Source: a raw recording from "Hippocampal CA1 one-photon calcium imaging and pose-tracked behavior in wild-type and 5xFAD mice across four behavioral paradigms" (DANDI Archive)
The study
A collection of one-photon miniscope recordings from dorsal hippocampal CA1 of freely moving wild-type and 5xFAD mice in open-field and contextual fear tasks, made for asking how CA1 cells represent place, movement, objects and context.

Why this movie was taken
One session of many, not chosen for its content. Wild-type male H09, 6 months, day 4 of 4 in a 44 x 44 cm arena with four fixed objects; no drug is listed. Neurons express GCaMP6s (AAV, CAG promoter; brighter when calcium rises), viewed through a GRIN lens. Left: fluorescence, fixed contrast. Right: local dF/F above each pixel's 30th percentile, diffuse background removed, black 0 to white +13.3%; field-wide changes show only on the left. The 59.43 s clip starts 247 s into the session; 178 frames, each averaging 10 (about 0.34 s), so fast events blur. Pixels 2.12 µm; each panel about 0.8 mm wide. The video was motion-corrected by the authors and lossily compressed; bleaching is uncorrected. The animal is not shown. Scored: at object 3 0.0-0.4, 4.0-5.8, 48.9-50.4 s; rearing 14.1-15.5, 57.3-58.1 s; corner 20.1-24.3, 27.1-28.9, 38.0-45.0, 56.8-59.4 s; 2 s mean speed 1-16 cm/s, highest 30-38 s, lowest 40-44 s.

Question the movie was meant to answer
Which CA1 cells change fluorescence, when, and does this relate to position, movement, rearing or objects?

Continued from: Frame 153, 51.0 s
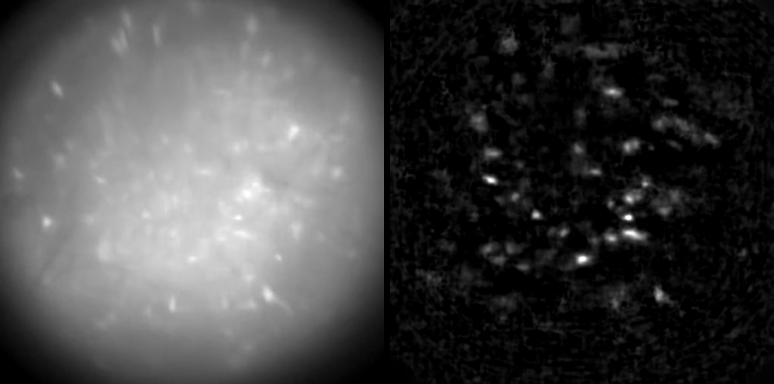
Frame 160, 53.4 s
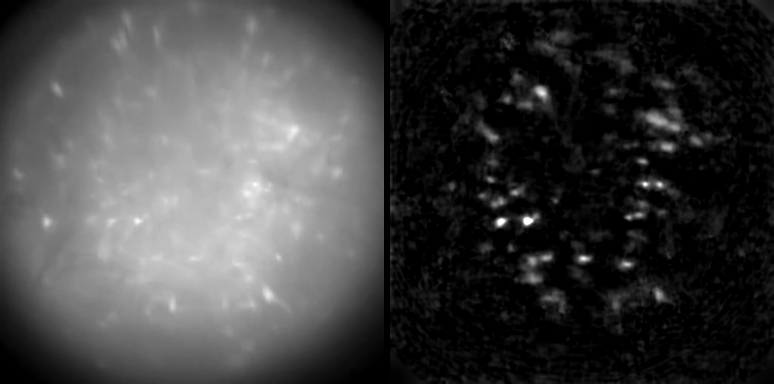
CA1 replaces most of the object 3 set with newly active cells one to three seconds after the visit. A cell left of centre is faint at 51.7 s and very strong by 52.4 s, so it probably fired an intense burst. It stays bright to 53.4 s, when another cell to its left jumps from near darkness within one frame. Both stand out as new raw spots, supporting real calcium rises. Two cells right of centre are clear by 52.7 s and strengthen together, while one high and left of centre emerges at 53.1 s. At 53.4 s several more scattered spots appear in the same frame as the left-hand jump, one of the largest joint onsets so far. A shared burst of input could cause this, though sideways stretching of spots increases at the same moment, so image distortion may add to the weaker ones.

The left cell, the compact cell and the elongated group fade, as expected when firing slows and GCaMP6s releases calcium. The cell below the centre, lit since 48.3 s, dims only a little, favouring repeated firing over slow decay alone.

No scored behaviour coincides, so a path through successive place fields is plausible but untested. Broad raw fluorescence falls by about 7% after 51.7 s, as the mouse slows (11 cm/s over 50-52 s, 4 cm/s over 52-54 s), so the glow again follows movement.

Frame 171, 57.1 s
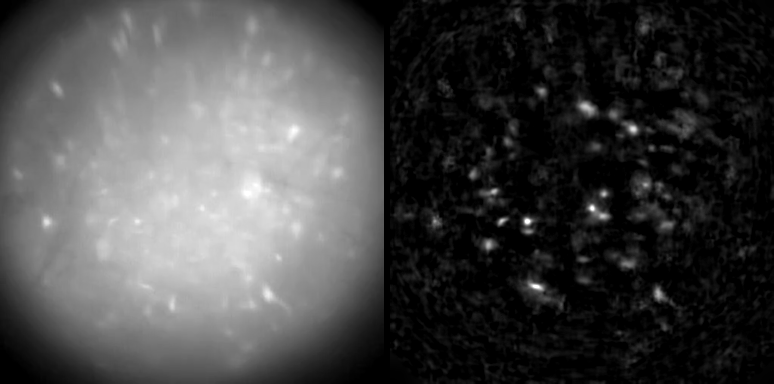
CA1 winds down its post-object set, then recruits a new group as the mouse reaches a corner (scored from 56.8 s), just before the next rear (57.3 s). The bright pair left of centre shrinks over nearly four seconds, the left member more, as expected when firing tapers and GCaMP6s releases calcium. The paired cells right of centre and the cell below the centre also fade. Two cells join on their own schedules: one above and right of centre emerges at 54.7 s and stays strong from 55.7 s, while one below the left pair peaks near 55.7 s and then dims.

Between 56.4 and 57.1 s, a compact central cell with close neighbours, a broader one above it and an elongated one at the lower left switch on. The central and lower-left cells also appear as new raw spots, supporting real calcium rises. The approach, the corner or preparation to rear could drive them; the rear itself has not yet been scored.

Broad raw fluorescence peaks at 55.4 s, slips back until 56.7 s, and then rises by about 4% within one frame to 57.1 s, just before the rear. The mouse is slow at this point (3 cm/s over 56-58 s), so running does not explain this step. It could reflect stronger shared input as the mouse rears up, though tilting of the head and a small movement of the tissue may contribute.

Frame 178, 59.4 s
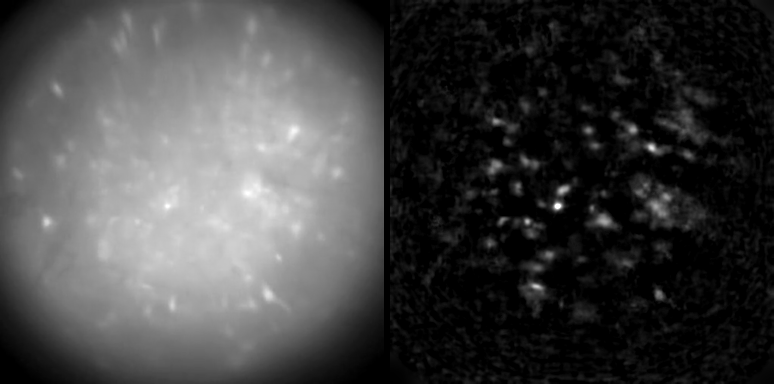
CA1 makes one more handover around the end of the second rear (57.3-58.1 s), with the mouse still in the corner. During the rear only a few weak newcomers appear, including a small cell left of the central one at 57.4 s. A cell right beside that newcomer is barely visible at 57.8 s but near the display ceiling by 58.1 s. Its upper neighbour follows at 58.4 s, and another high and to the right strengthens over the same frames. The brightest is also a new raw spot, supporting an intense burst. It lies where a cell was lit at 8-10 s, and the high right one lies at the site that stayed lit from 32.6 s, so both are probably earlier cells firing again. Coming down from the rear could trigger them, but so could a new position or heading in the corner.

The central and broader cells recruited before the rear, and the left pair, fade as expected after firing slows, so rearing did not sustain them. The cells active around this rear are largely not those of the first, so no common rearing set appears. Broad signals right of centre build by 59.4 s, perhaps from out-of-focus cells.

Raw fluorescence stays raised through the rear and falls by about 5% by 58.4 s, so shared input probably weakens as the mouse comes down. Across the minute, turnover continues with and without scored behaviour, but some cells return after tens of seconds; relating them to place needs the path and repeated visits.

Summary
Dorsal CA1 pyramidal cells integrate CA3 and entorhinal input and, in other work, fire in bursts at particular places. GCaMP6s turns those bursts into fast rises and slow fades. Throughout this minute a small subset of labelled cells was active, and its membership kept changing: the pattern of lit cells kept about half its likeness after 3 s and almost none after 10 s. A central group at 0.0 s gave way to new cells by 5-12 s. Scattered cells joined during the first rear (14.4-15.4 s), and others high in the field and around the centre by 17.5 s. Activity narrowed in a corner (20-24 s), then passed to a lower-left group by 30.9 s and to an intensely active cell right of centre from 32.6 s. More groups followed in a corner (38.3-40.6 s), before and during the object 3 visit (48.3-50.7 s), after it (52.4 s) and around the end of the second rear (58.1 s). Turnover was not complete: several sites relit tens of seconds later. Meanwhile the broad glow rose when the mouse ran and fell when it slowed.

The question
Partly. The movie clearly shows which cells change and when: compare the largely different active sets at 0.0, 17.5, 31.9, 40.6 and 59.4 s.

The clearest link to behaviour is between movement and the shared signal. Broad fluorescence was high in the runs at 30-32 and 34-38 s, dipped in the pause between them (2 cm/s) and was lowest at 40-45 s (1-2 cm/s). Over the minute it correlated with mean speed at about 0.6, nearly 0.8 if read 0.5-1 s later, and four other recordings of the same kind agreed (0.4-0.7). Bright resting cells kept their contrast, so a focus shift is not the main cause. Neuropil and out-of-focus activity is the likely source; tissue movement or blood-volume changes are not excluded. The sparse cells did not follow the glow and often thinned out during runs. The glow also stepped up around both rears.

For object 3, a compact cell and a near neighbour were bright around all three visits (0.0, 5.0 and 48.0-51 s). In the previous day's recording the same two sites lit just after one of two visits. This is suggestive, but among about 160 active sites two such matches can arise by chance, and much of the last visit's group was active beforehand. Corner visits recruited no consistent set, and cells active around the two rears differed. Position cannot be tested without the path and repeated passes.

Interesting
1. Some cells stayed active far longer than others. The cell right of centre was lit from 32.6 s beyond 38.9 s: it lost roughly 40% of its peak by 36 s, then held level for about three seconds before fading, while a central cell lasted about a second. The plateau favours renewed firing over slow calcium clearance, perhaps in a large place field. The difference is clear, its cause uncertain. Full-rate event inference aligned to the path, with electrical recording, would help.

2. Two cells about 160 µm apart switched on together at 40.3 s, when the mouse was almost still. They could belong to one assembly, perhaps activated in a ripple. I am fairly sure of the shared onset within 0.34 s, but not of the cause. Repeated coactivation tested against shuffled timing, plus ripple recording, could test this.

3. A lower-right cell with a tapering process, bright in raw fluorescence throughout, brightened slowly from about 20 s to 40 s and then held to the end, while other bright resting cells did not share this rise. It could be an interneuron, or a pyramidal cell with a dendrite in view; a local change of depth could contribute. Confidence is low. Interneuron-specific labelling or post-hoc staining could identify it.

